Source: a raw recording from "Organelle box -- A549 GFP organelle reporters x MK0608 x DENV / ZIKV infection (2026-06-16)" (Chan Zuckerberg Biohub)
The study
Live A549 human lung adenocarcinoma cells, each well carrying one GFP organelle marker and one mCherry virus reporter, are imaged with or without dengue or Zika virus, and with the viral replication inhibitor MK-0608 or its solvent DMSO.

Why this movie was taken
It is one of 16 fields of well C4 (Zika virus, DMSO vehicle, no inhibitor), in a collection made to compare organelles and reporter across infection and drug conditions. Top left: GFP-SEC61B, endoplasmic reticulum. Top right: label-free phase, one plane. Bottom left: mCherry pAL17, a ZIKV translocation sensor; from general knowledge, such sensors are anchored in the endoplasmic reticulum and enter the nucleus once cut by the viral protease. Bottom right: merge, GFP green, mCherry magenta. Four frames, at 0, 6, 12 and 18 h after the first; filming began a few hours after virus was added, exact delay and dose not given. 0.353 µm per pixel. Spinning-disk confocal; GFP is a maximum projection that may not span the full cell depth. Gamma 0.7, fixed contrast; bright parts can saturate. No bleaching, drift or focus correction. Cells can move, divide or detach unseen between frames.

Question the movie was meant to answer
In Zika-exposed cells without inhibitor, do the endoplasmic reticulum marker, the sensor's location and the cells' appearance change over 18 h, and if so how and when?

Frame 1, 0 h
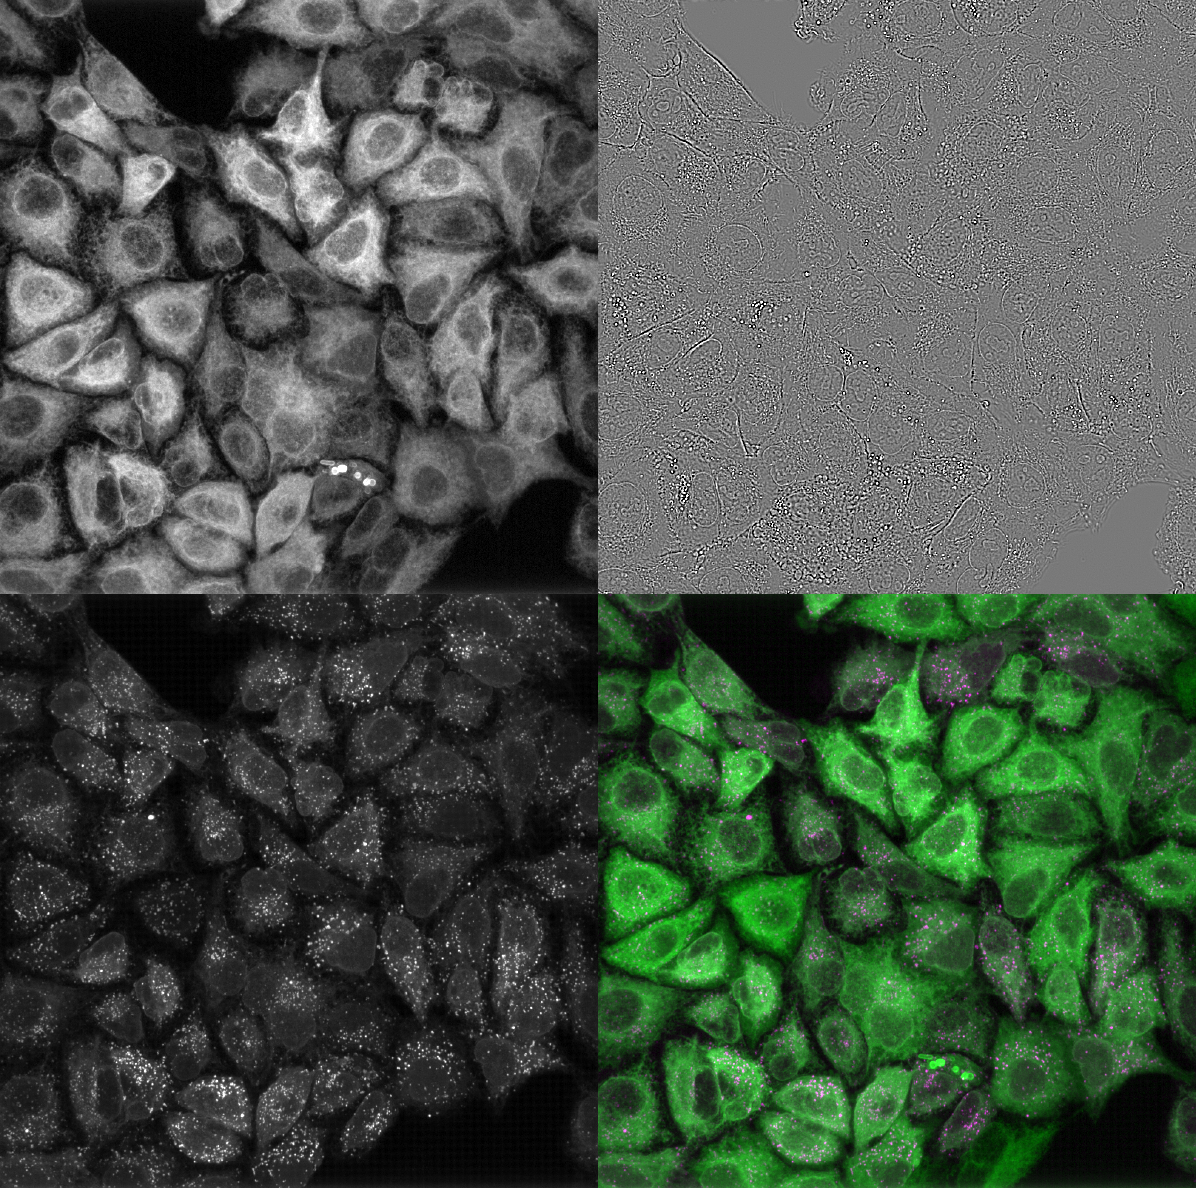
These A549 lung cells carry both the membrane system Zika virus uses and a sensor for its protease. SEC61B is part of the channel that passes new proteins into the endoplasmic reticulum (ER), so its GFP fusion outlines that network and the continuous nuclear envelope. From other work, Zika's polyprotein is made at the ER, where the viral protease NS2B-NS3 cuts it and replication compartments form as membrane invaginations. Protease activity should release the mCherry sensor from the ER into the nucleus; with only DMSO present, nothing blocks viral replication.

At this point the ER looks largely intact: SEC61B spreads through the cytoplasm and rims darker nuclei, without the compact perinuclear mass typical of advanced infection. Its level varies between cells, probably through unequal expression, and one cell holds intense SEC61B globules, perhaps aggregates or stacked membrane. The sensor forms a faint cytoplasmic and nuclear-rim signal plus many puncta, possibly mCherry accumulated in lysosomes. No nucleus is clearly filled, so substantial cleavage is not evident, although virus may already have entered. Most cells are flat and attached in a nearly continuous layer with a few gaps; several have lobed nuclei, which alone does not indicate infection.

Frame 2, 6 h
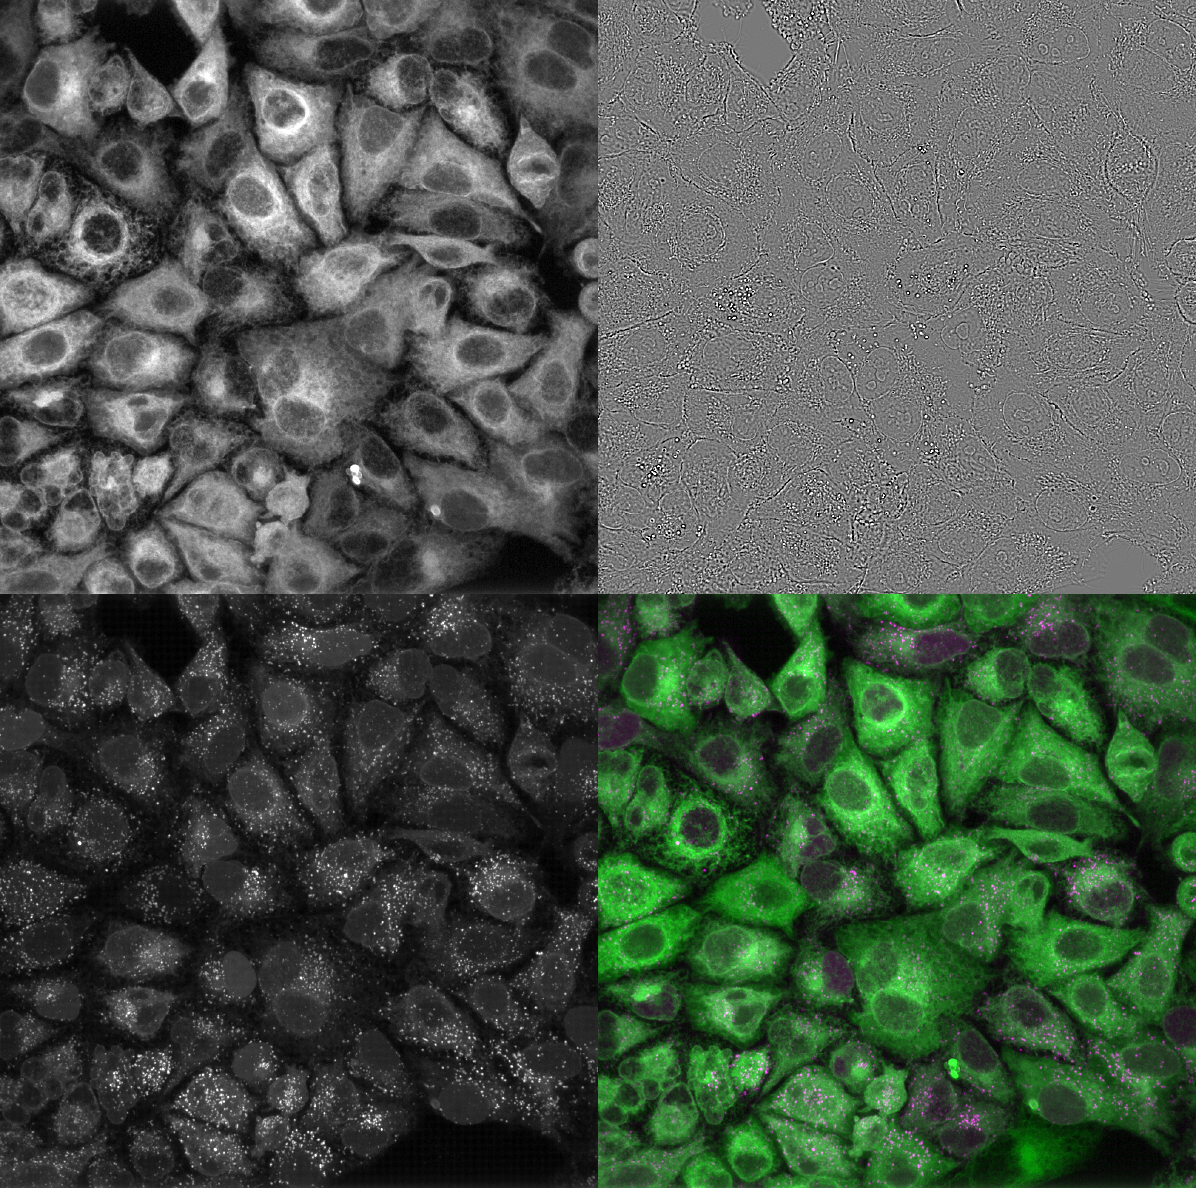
Zika's protease has probably become active in some cells: the mCherry sensor now fills several nuclei evenly, above the surrounding cytoplasm, where at 0 h it mainly traced rims and puncta. This fits NS2B-NS3 cutting the sensor free of the ER so that it enters the nucleus, and implies that viral protein has been made there. The signal is still weak and many nuclei remain dim, so cells are probably at different stages; unequal sensor expression could add to the spread.

The ER is beginning to reorganize in a minority. Some sensor-positive cells concentrate SEC61B beside the nucleus, consistent with viral membrane remodelling, though an ordinary crowded ER could look similar. Most cells keep a spread network.

The layer remains alive and motile: cells have moved into the upper gap, and one, with ER flanking a clear central band, is probably in metaphase. A small rounded cell with fragments beside it may be dying, which is not specific to infection.

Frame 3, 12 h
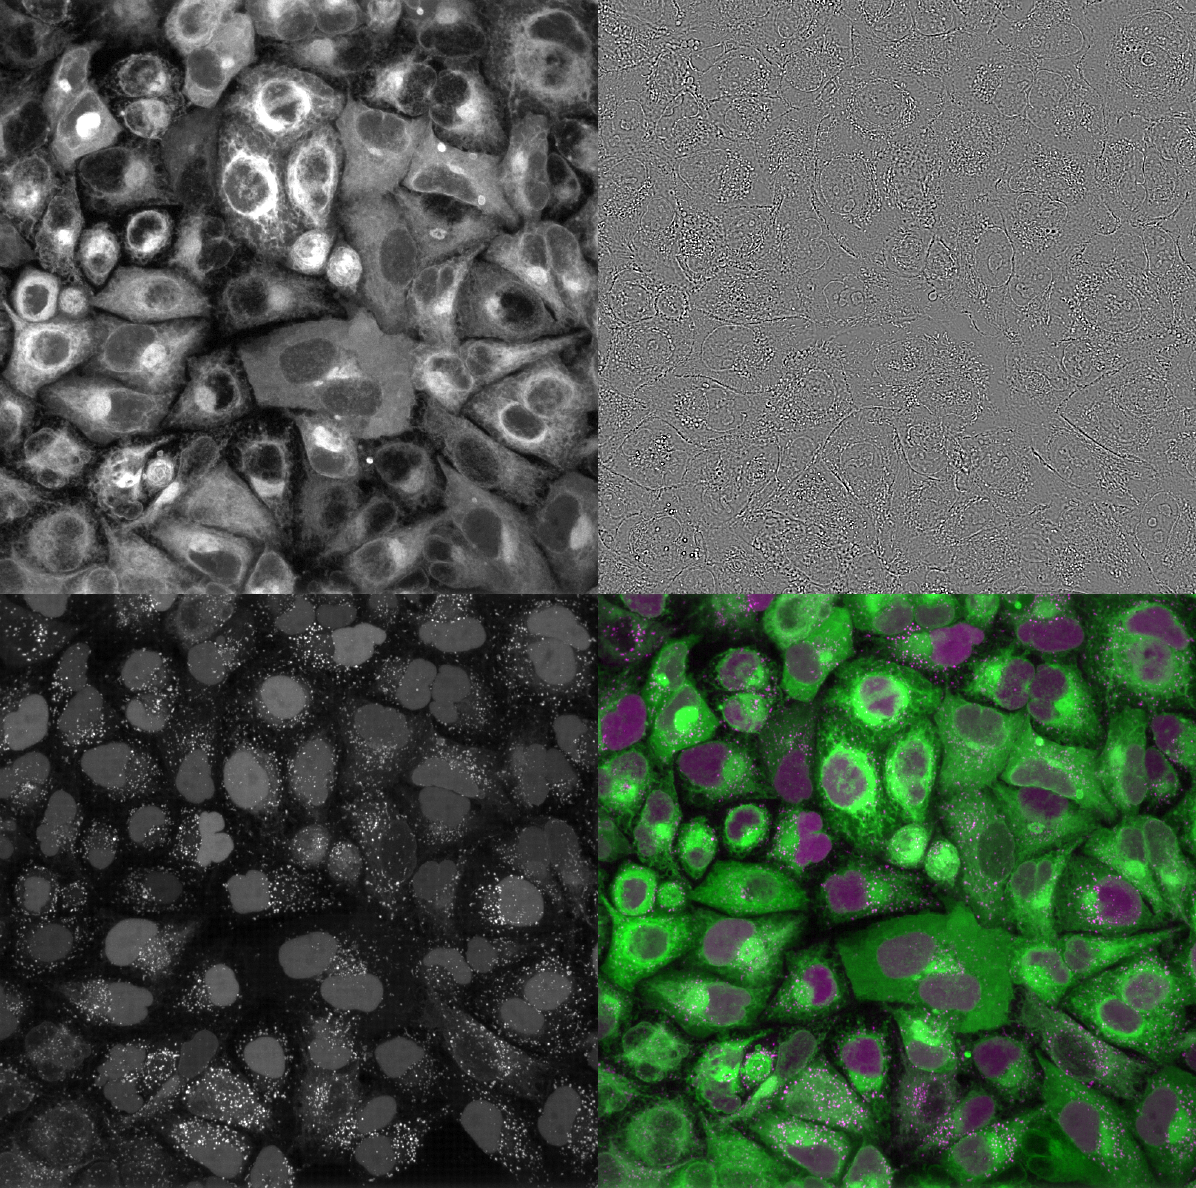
Zika infection now appears productive across most of the layer. The sensor fills the majority of nuclei evenly, well above a cytoplasm that has dimmed except for puncta, as expected if NS2B-NS3 has cut it free of the ER. This strengthens the earlier reading of weak nuclear signal as protease activity. Roughly ten cells still lack a filled nucleus, many of them toward the lower edge and one elongated near the centre; they may be uninfected or at an earlier stage. The persistent puncta fit mCherry held in lysosomes, out of the protease's reach.

ER remodelling has spread too: many sensor-positive cells now gather SEC61B into a compact mass beside the nucleus, often nestled in a nuclear indentation, and a few hold smooth or hollow SEC61B globules. The masses are probably viral replication membranes drawn together, though this marker cannot show viral RNA. The order of events is not uniform. Some cells have filled nuclei with only perinuclear rings or a spread network, whereas one cell at the left had loosely gathered ER at 6 h without nuclear filling and has both a filled nucleus and a compact mass now. Cleavage and condensation therefore probably overlap. A large binucleate cell holds dense ER between its filled nuclei, with smooth, unresolved SEC61B elsewhere.

Most cells remain attached and have closed the upper gap, leaving a smaller one at the lower edge; a few small rounded cells could be dying or dividing.

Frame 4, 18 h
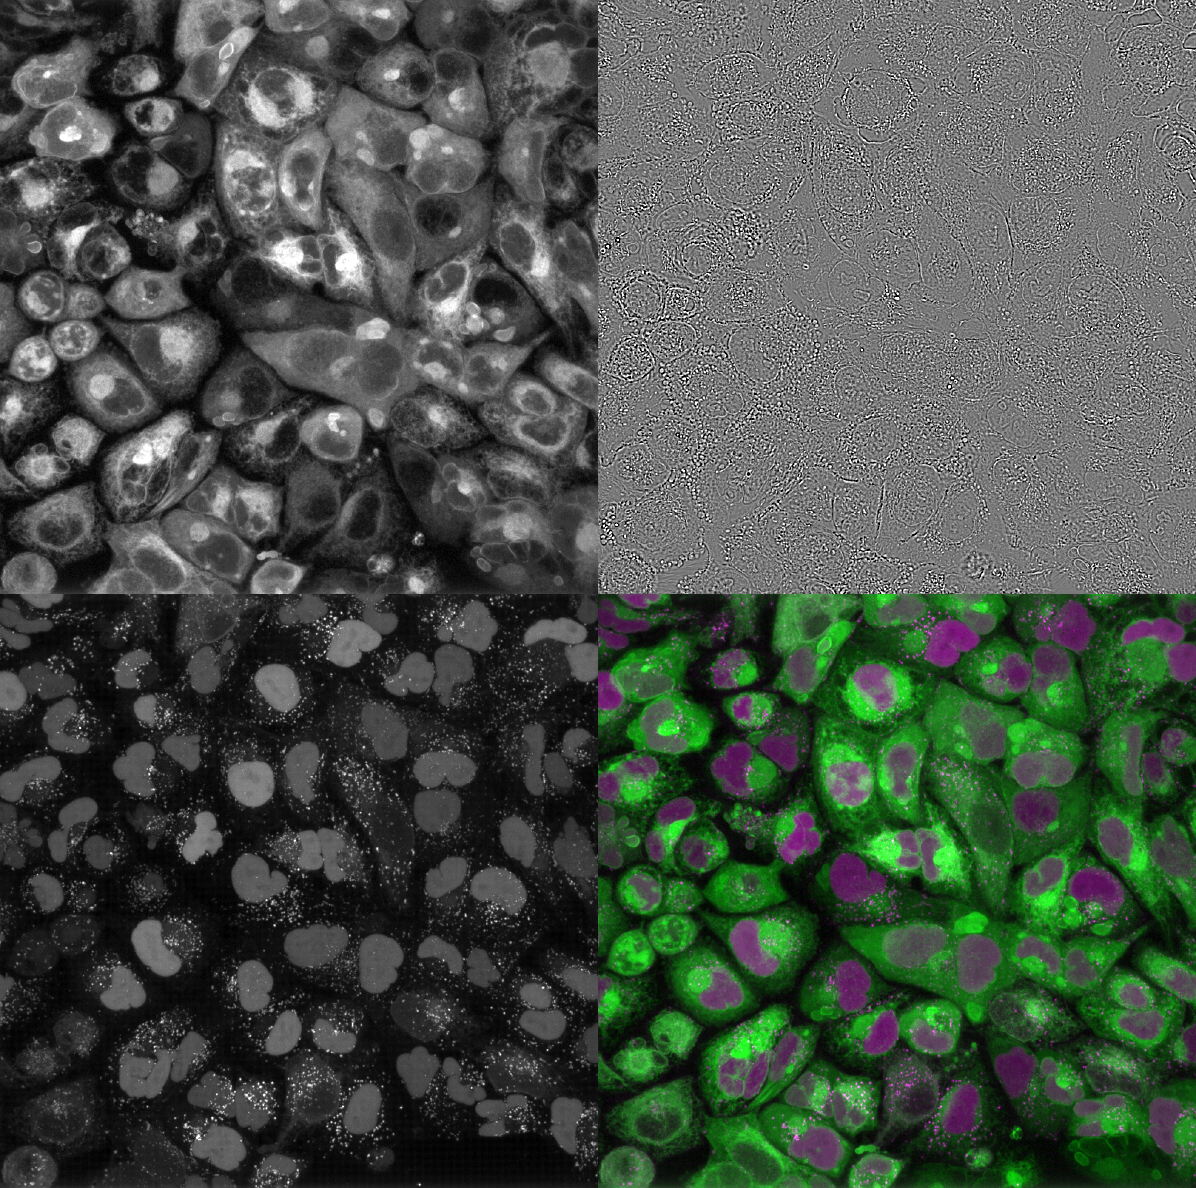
Infection deepens in cells already showing protease activity rather than clearly reaching new ones. In 19 nuclei followed from 12 h, the sensor signal rises by about a quarter at the median and the surrounding cytoplasm dims by a similar fraction, fitting continued cleavage by NS2B-NS3 or accumulation of the freed sensor. Several cells still lack clear filling, including the elongated one near the centre, the lower-left one and others near the lower edge that were also unfilled at 12 h.

More cells now hold a rounded SEC61B mass that seems to press the nucleus into a kidney or lobed shape. Among three neighbouring upper cells with filled nuclei and thick ER rings at 12 h, one now has a mass at one pole of the nucleus plus patches across it, one has opposed crescents on both sides, and the third has small flanking clumps. Their ER thus breaks from rings into local masses after filling. By contrast, an unfilled cell near the lower right has gathered its ER too, so filling need not come first. Smooth and hollow SEC61B globules are more frequent, perhaps stacked or swollen ER; marker overexpression could contribute.

The bright rounded pair seen at 12 h has probably flattened into two sensor-positive cells, fitting recent division. At the left, vesicular fragments lie where rounded cells stood, probably a cell that broke up, and fragments at the lower edge also suggest death. Two rounded cells beside them, with clumped ER and dispersed sensor, could be dying or dividing. Small gaps have opened, but most cells remain attached.

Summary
Zika makes its polyprotein at the ER, where NS2B-NS3 cuts it; the same protease should free the sensor to enter the nucleus. At 0 h the A549 cells kept a spread SEC61B network, and the sensor marked rims and puncta. By 6 h a few nuclei had filled weakly and a minority of cells held ER beside the nucleus. By 12 h most nuclei were filled, the cytoplasmic sensor had dimmed except for puncta, and many cells had a compact juxtanuclear ER mass, probably gathered viral replication membranes. By 18 h filled nuclei were about a quarter brighter, more cells had ER masses, often in nuclear indentations, and smooth or hollow SEC61B globules were more frequent. Several cells, largely the same ones, stayed unfilled. Some cells appeared to divide, while fragments, clearest at 18 h, suggest limited death. Most cells stayed attached. Protease activity and ER remodelling overlap, both growing mainly between 6 and 12 h, and damage is clearest late.

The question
Largely answered for this field. All three features change. The sensor moves into a few nuclei by 6 h and most by 12 h, then intensifies there by 18 h. The ER begins to condense in a minority at 6 h, does so in many cells by 12 h and is more heavily remodelled at 18 h. Cell appearance changes least: the layer nearly fills its gaps by 12 h, then shows more debris and small openings at 18 h. Another Zika and DMSO field from this well follows the same course. Two uninfected DMSO fields show no widespread nuclear filling, compact ER masses or cytoplasmic dimming through 18 h. Two Zika fields with MK-0608 change later and less, with clear nuclear filling and some ER masses mainly at 18 h. This supports Zika as the cause of sensor movement and ER condensation, with the inhibitor delaying rather than abolishing them. It does not settle the cause of the deaths. Timing is known only within six-hour intervals from an uncertain infection start, and each condition compared here comes from one well.

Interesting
1. Cleavage and ER condensation do not keep a fixed order. Three upper cells had filled nuclei with thick ER rings at 12 h and local masses at 18 h, whereas a left-hand cell had loosely gathered ER at 6 h before its nucleus filled. Moderate confidence; crowded ER also occurs in uninfected cells. In other live imaging, Zika-induced ER clusters grow, merge and converge beside the nucleus [PMC10754076]. Image every 15–30 minutes, track single cells and stain for NS3 and double-stranded RNA.

2. An elongated central cell, a lower-left cell and a few others lacked filled nuclei at both 12 and 18 h amid positive neighbours. They may be uninfected, interferon-protected or poor reporters; one near the lower right gathered its ER by 18 h, so it may be infected but late. Low confidence in the cause. Stain for viral envelope protein and interferon-induced proteins, and test a JAK inhibitor.

3. Nuclei become kidney-shaped or lobed around ER masses. The masses may push on the nucleus, or the cytoskeleton may reshape both; lobed nuclei were present at 0 h and are common in uninfected cells, so only the fit between mass and indentation is informative. Moderate confidence in the association, low in the cause. Because Zika-induced ER clusters move independently of microtubules and actin [PMC10754076], track a nuclear-lamina marker against mock and perturb vimentin first, while checking viral replication.

